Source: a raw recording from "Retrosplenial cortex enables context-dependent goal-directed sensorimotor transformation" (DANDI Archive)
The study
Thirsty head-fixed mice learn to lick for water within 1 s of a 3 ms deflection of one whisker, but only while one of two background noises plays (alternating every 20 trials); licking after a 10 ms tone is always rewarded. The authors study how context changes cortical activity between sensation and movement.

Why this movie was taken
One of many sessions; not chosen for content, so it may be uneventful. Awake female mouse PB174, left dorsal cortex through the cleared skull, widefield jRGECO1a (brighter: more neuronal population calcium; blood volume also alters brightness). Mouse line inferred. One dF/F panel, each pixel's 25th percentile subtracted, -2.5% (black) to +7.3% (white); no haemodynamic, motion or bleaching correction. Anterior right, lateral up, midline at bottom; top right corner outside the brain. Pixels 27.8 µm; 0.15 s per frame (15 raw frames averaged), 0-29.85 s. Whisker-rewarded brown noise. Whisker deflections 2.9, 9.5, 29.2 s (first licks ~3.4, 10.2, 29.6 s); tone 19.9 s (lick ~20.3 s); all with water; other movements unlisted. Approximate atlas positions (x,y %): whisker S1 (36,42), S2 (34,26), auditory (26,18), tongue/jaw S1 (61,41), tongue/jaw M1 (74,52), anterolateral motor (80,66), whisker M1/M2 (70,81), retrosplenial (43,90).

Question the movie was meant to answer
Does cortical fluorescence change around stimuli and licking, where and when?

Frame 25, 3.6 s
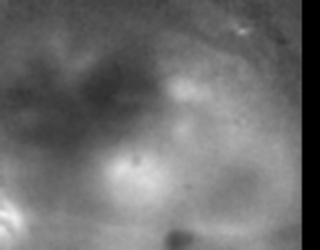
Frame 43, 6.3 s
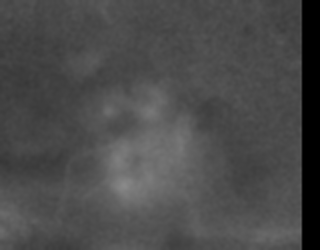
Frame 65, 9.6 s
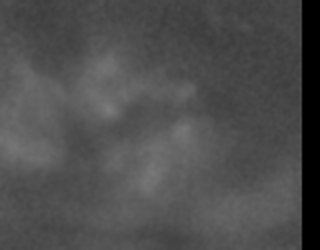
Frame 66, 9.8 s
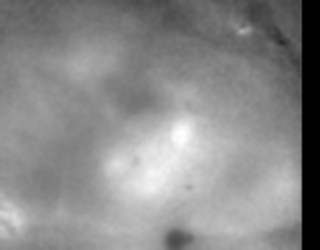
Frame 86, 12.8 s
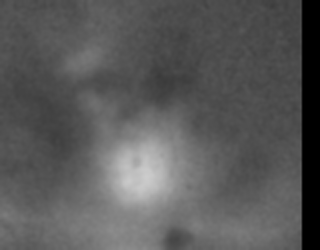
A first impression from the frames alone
A fixed lateral focus accompanies body activity: possible limb/trunk part of S2. Frames: the same compact, often bar-like focus appears at 4.2, 5.8, 10.2, 10.9, 12.8, 17.9, 21.3 and 22.1 s, and faintly at 6.3 and 22.4 s. Probable hindlimb/trunk cortex is active each time. It appears after whisker rewards, after the tone reward, and at 17.9 s with no listed stimulus. It stays while tongue/jaw S1 is weak (5.8, 12.8 s), so it follows the body patch better than licking. The notes treated parts of it as auditory or S2 activity. Knowledge: S2 holds its own body map and exchanges signals with S1. Inference: this may be the limb/trunk part of S2. Against a strict pairing, the 27.9 s body surge shows no clear bar. Movement or drinking sounds reaching auditory cortex are an alternative.

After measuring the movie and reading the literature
Second body map probably lights up during movement
In all five calcium movies (four mice), a small bar on the side of the brain brightens together with the region thought to sense the hind body, and it is probably the matching part of the second touch area, although body movement itself was not recorded.

First, what could not be tested: no limb video, microphone or passive body touch was available, so neither the identity of this cortex nor body movement as the cause is shown.

What is seen is firm. When the medial patch, probably hindlimb and trunk primary cortex, becomes active, a small oblique bar on the side of the brain brightens. In the main movie its peak returns to about (83,65) px in every named episode, and it follows the body patch (partial r=0.88), not tongue cortex (0.02). The reported 27.9 s exception is only weak.

The bar appears in 5 of 5 calcium movies from 4 mice, loading on the body patch and not on tongue or whisker cortex. Searching from the bar back to medial cortex finds the posterior-lateral body patch in 5 of 5 (r 0.90-0.97). Choosing the place in one half and testing in the other gives 0.85-0.96 in 9 of 10 tests and 0.52 in one; 0 of 757 control positions match it. The one tdTomato movie lacks it, but has no task licks.

The pairing is not strict. Of 22 focus onsets, 20 have body activity. Of 23 body onsets, 22 show a rise but only 14 exceed quiet fluctuations. The exact position also depends on method, and one shared ROI fails across mice.

Could processing have made it? Subtracting a percentile only shifts each pixel. Averaging to 0.15 s hides lead and lag, so feedback cannot be told from command. My annulus and global subtraction impose negative correlations elsewhere, but the 757 controls had the same treatment. Blood was not corrected; zero-lag peaks in 5 of 5 argue against it, with a one-frame later shoulder in two movies. The excerpts are 30 s each, so rates are not general.

The best reading is limb/trunk S2, about 80%. It lies about 0.5-0.7 mm behind whisker-evoked S2 in four movies. Mouse S2 has trunk, tail and hindpaw responses (PMC6972923); in the agouti these parts lie caudally, beside auditory fields (PMC6339897). Against this, a published hindlimb S2 target seems more anterior, and a forelimb share is open because the patch includes forepaw cortex. Sound is the main rival: the single tone lit another spot first, and PB186 shows the bar without a listed lick, but movement noise is not excluded.

The nearest paper opened, PMC6972923, already maps the body in mouse S2. What is left is co-activation in awake mice without applied body touch. The source paper's searched text does not report it. This is a new case of a known kind, useful as a caution when placing S2 or auditory regions of interest.

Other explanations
1. Dorsal auditory or bimodal border cortex driven by movement or drinking sounds, about 10%. For: adjacent to the auditory landmark; no microphone; agouti S2 trunk/hindlimb sites border bimodal sites. Against: the single tone in the main movie first lights (67,54), with the usual focus place dominating from about 20.4 s (n=1 tone); it rises without a listed lick or reward in PB186.
2. Forelimb rather than hindlimb/trunk S2, not separated by these data (part of the uncertainty in the 80%, which is for limb/trunk S2 with hind body favoured). For: forepaw weights in PB174 b and PB178. Against: best partner is at the posterior-lateral part of the patch in 5 of 5.
3. Licking or tongue S2, about 2%. Against: near-zero tongue weights in 5 of 5 and dissociated states.
4. Whisker S2, about 3%. Against: evoked whisker S2 is more anterior; whisker S1 seeds pick a different place in the maps. For: unlisted whisking was not measured.
5. Blood, brain motion or processing, about 3%. For: no haemodynamic correction; in PB178 and PB188 the zero-lag peak has a one-frame-later shoulder (0.46, 0.35). Against: zero-lag peak in 5 of 5, absent in tdTomato, 0 of 757 control positions.
6. Arousal or global signal, about 2%. Against: survives global removal.

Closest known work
Nearest: PMC6972923 (opened): voltage-dye imaging of anaesthetised mouse S2; trunk, tail, forepaw and hindpaw responses in one mouse drew a mirrored S2 body map. Same: body territory beside whisker S2. Differs: passive touch, anaesthesia; the panel could not be seen, so positions were not compared. Left as new: co-activation in awake, unstimulated-body conditions, 5 movies.
PMC6339897 (opened): agouti S2; trunk at the caudal border, hindlimb caudal and lateral, beside auditory/bimodal sites. Other species.
PMC10861531 (opened): mouse hindpaw S2, photometry and manipulation; no cortex-wide spontaneous map in passages read; target appears more anterior.
PMC6814845 (opened): anaesthetised mouse voltage-dye imaging covering hindlimb primary and secondary regions, with hindlimb S1 seed maps. Similar method; its figures, which may show S2, were not seen.
PMC7026117 (opened): spontaneous hindlimb/forelimb motifs, some awake; S2 not described in passages read.
PMC10097678 (opened): awake forelimb proprioception wide-field; passages read concern forelimb S1 and motor cortex.
PMC5328594 (opened by keyword): lists S2, hindlimb and trunk labels.

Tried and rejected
Plain correlations are not evidence: the focus correlates at 0.65-0.87 with every region through the global signal.
A fixed ROI at (82,65) fails outside PB174: r=-0.02 in PB178, 0.43 in PB188, 0.31 in PB186. The bar sits elsewhere in those mice; places chosen from the same data are circular, hence the split-half test, reverse search and 757 controls. One split half is weak (0.52, PB186), where one half has a single body bout.
Simple global-regressed body maps give only weak values at the fixed focus point, -0.18 to 0.39.
Partialling neighbouring cortical seeds lowers the local peak to 0.32-0.83 and in three movies moves it off the bar's centroid.
A body seed without amplitude weighting peaked away from the centroid in PB174 b and PB186, so the bar's exact centre depends on method.
Body onsets: 9 of 23 without a clear rise; focus onsets: 2 of 22 without body.
Ordered limb map along the bar: inconsistent, not claimed.
Negative auditory correlations are partly built in by annulus and global subtraction and not used.
In tdTomato the locally filtered body seed also exceeds its shifted null (0.62 against 0.47), but with slope 0.03 and no specificity.

